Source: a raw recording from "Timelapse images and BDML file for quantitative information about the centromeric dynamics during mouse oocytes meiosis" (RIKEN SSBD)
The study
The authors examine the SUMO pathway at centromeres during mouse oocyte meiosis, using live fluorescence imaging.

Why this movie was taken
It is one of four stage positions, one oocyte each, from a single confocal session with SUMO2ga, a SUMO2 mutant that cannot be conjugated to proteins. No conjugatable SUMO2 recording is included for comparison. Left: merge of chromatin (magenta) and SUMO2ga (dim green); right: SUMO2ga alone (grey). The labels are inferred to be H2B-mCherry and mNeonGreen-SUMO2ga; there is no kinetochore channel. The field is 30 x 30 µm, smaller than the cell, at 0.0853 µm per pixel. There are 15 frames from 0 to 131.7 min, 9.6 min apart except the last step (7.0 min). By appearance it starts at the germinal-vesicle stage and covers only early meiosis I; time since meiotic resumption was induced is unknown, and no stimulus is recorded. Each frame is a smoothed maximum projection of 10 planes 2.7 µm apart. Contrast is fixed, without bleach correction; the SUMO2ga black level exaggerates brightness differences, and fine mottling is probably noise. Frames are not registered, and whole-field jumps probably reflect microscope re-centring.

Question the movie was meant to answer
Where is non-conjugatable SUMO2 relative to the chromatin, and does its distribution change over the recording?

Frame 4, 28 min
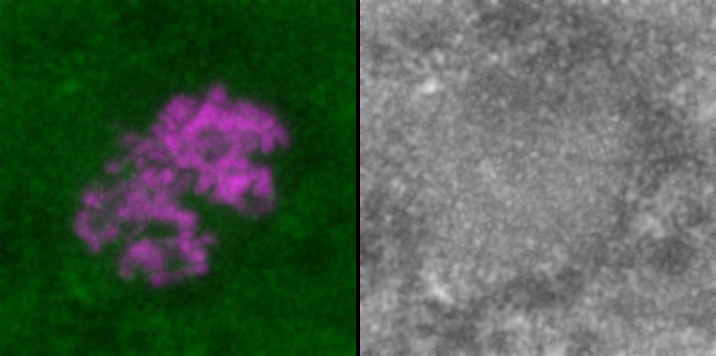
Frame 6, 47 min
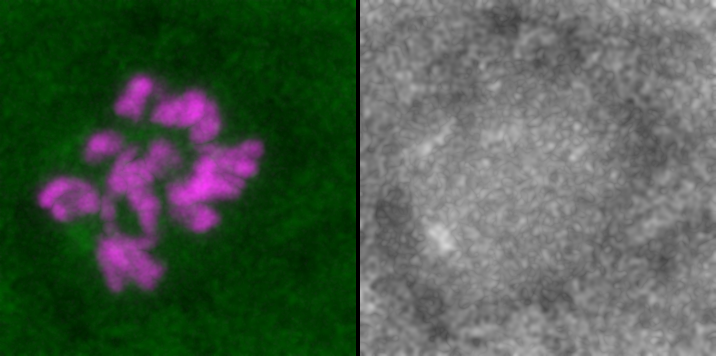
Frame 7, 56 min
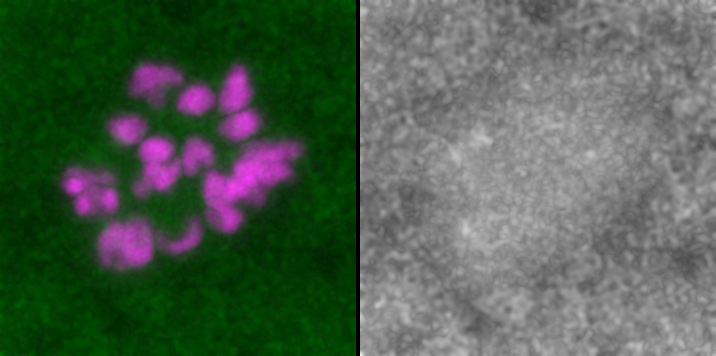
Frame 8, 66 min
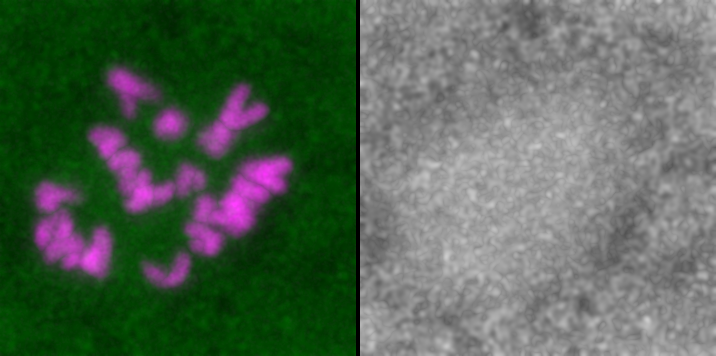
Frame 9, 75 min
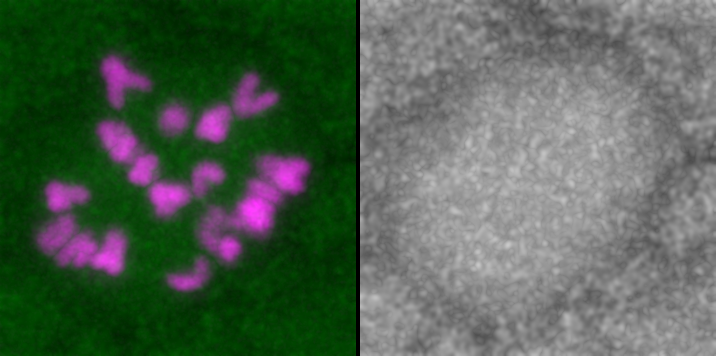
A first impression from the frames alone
A nucleus-like SUMO2ga compartment re-forms around the chromosomes without an envelope. Seen: SUMO2ga loses nuclear enrichment at 28 min, occupies a smooth zone of about 17 µm by 47 min, then fills a rimmed zone of about 22-23 µm by 94 min. By 85-94 min its excess over the outlying cytoplasm is again about the nuclear value. No bivalent is outlined. Known: organelles gather around forming oocyte spindles, and in worm oocytes volume exclusion concentrates even inert proteins there. Inference: crowding by organelles recreates a nucleoplasm-like compartment that can enrich small proteins without binding or conjugation. Weak non-covalent retention in the spindle region is the alternative. Either way, regional enrichment of a SUMO probe cannot be read as conjugation.

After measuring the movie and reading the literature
Unattachable SUMO pools faintly around mouse oocyte chromosomes
After the nucleus of a mouse egg cell dissolves, a form of SUMO that cannot be attached to other proteins becomes, in all four cells filmed, a few percent brighter in the space around the chromosomes than in a ring just outside, but it is strong and back to its earlier nuclear level in only one, and the cause was not tested.

The cause of this pattern cannot be tested with these files: there is no inert protein, no organelle label and no single planes. What can be tested is whether a regional excess of non-conjugatable SUMO exists, where it lies and how often.

It exists. Measured only in the gaps between chromosomes, SUMO2ga is brighter than in a ring just outside in 41 of 41 post-breakdown frames from four oocytes. Thirty-one exceed the highest of 336 control discs placed away from the chromosomes, including all 16 frames from the last four time points. The excess is small, about 2-6% in three oocytes and up to 17% in the main one.

In the main movie the first reader's sequence holds. The nuclear excess of 8-14% nearly disappears at 28 min (2%, 8 of 12 sectors), returns to 9% at 47 min in a zone about 17 µm wide, and reaches 12-17% at 94-122 min in one 22-23 µm wide. The other three show a weaker version: values close to the controls soon after breakdown, then a modest rise. Two never regain the nuclear value, and none has the strong dark rim. In one, the outlying cytoplasm ends nearly as bright as the zone. The main movie's rim was already present around the germinal vesicle.

Projection does not create such an excess in simulation, and neither does centre-bright illumination, since it persists when chromosomes are off-centre. Absolute sizes remain soft because of display scaling, focus swings and possible autofluorescence.

The likeliest cause is exclusion of organelles from the chromosome territory. Mouse mitochondria and ER do gather around this region at this stage (PMC6959240; PMC3637269). Three results count against a simple version. The nearest known paper, in worm oocytes (PMC11222656), found that an inert 34 kDa monomer equalised after breakdown while a tetramer concentrated; tagged SUMO2ga is near the monomer's size. The zone is smoother than the cytoplasm in only two of four oocytes. And in three of four, green rises slightly with chromatin signal in all 29 frames, from bleed-through or weak association. Non-covalent holding therefore stays open.

The safe part is a caution: if the construct is what its name says, a regional SUMO signal around meiotic chromosomes is not by itself evidence of conjugation. That is probably why the control was filmed. The source paper could not be read. I rate this a new case of a known kind, partly confirmed, with its mechanism undecided. An inert fluorescent protein of equal size and charge, imaged in single planes, would settle it.

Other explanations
1. Weak non-covalent retention of free SUMO2 (SIM-containing proteins, or the mouse liquid-like spindle domain described in PMC10899211): about 25%. For: the worm size result; positive green-on-red slope in 29/29 frames of L1, L3 and L4. Against: the slope is absent in the main movie, where the zone is strongest, and H2B bleed-through could produce it.

2. Incompletely mixed nucleoplasm: about 10% as the main cause. For: low residual excess soon after breakdown in L4, L3 and L1 (1.03-1.05 by hull). Against: early off-chromosome values are within the null range and rise later; a freely diffusing protein should mix within 100 min.

3. Artefact of focus, projection, illumination, autofluorescence or display: about 10%. Display exaggerates contrast. Centre-bright illumination is not the cause: in L1 the nucleus is bright at the field edge (frame 4) and the excess stays at 1.037-1.051 with chromosomes off-centre in frames 13-15. Simulated projection does not create an excess. Frame-to-frame swings (main 1.166, 1.117, 1.146, 1.149, 1.082) mean focus or re-centring affects its size. Autofluorescence in the dim green channel is not excluded; bright patches beside the chromatin may raise some early L3, L4 and main values.

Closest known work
Nearest: PMC11222656 (opened; C. elegans oocytes). Same: soluble proteins without a specific binding site concentrate in the nuclear/spindle volume around meiotic chromosomes after GVBD; organelle volume exclusion proposed. Differs: worm; a tetramer concentrates but a 34 kDa monomer equalises, whereas about 38 kDa SUMO2ga here keeps a few percent. Left as new: a small, low-contrast excess of a non-conjugatable SUMO2 in four mouse oocytes.

PMC6959240 (opened; mouse oocytes). Same cell and stage: mitochondria gather round the spindle over 2-3 h, outside an ER-vesicle layer. Differs: the passages read report no inert soluble probe.

PMC3637269 (opened; mouse oocytes): ER ring around the spindle after GVBD. Differs: organelle only.

PMC10899211 (opened): describes the mouse liquid-like spindle domain of So et al. 2019 (itself not opened).

PMC4616058 (opened): SUMO-1 and SUMO-2/3 in mouse oocytes; no free-SUMO control in the passages read.

PMC9066052 (not opened, abstract only): membrane-free exclusion zone around the mitotic spindle.

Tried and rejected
- Green-channel Otsu segmentation: circular for ratios and often touched the field edge; replaced by the chromatin hull plus sectors and the off-chromosome test with control discs.
- Projection as the source: simulation gives 1.00, or 0.98 with mottled cytoplasm, when there is no excess.
- Centre-bright illumination: rejected with L1.
- 'Organelle-free because smooth' as a general statement: rejected, fails in L4 and L3.
- 'Excess never vanishes in the other oocytes', my own first reading from hull ratios: withdrawn, because off-chromosome values dip into the null range.
- Return to nuclear strength as a general rule: not supported.
- L1 frames 3-5 and 13-15 are badly framed and were given little weight, except for the illumination test.
- Side observation, not pursued: green brightens in the nuclear region in the last GV frame of 4/4 oocytes (main 154 to 169, L3 140 to 155, L4 152 to 156, L1 133 to 159 with a cut-off nucleus).
- Ten searches found no inert small-protein measurement around the mouse oocyte spindle; a limit of the search, not evidence of absence.

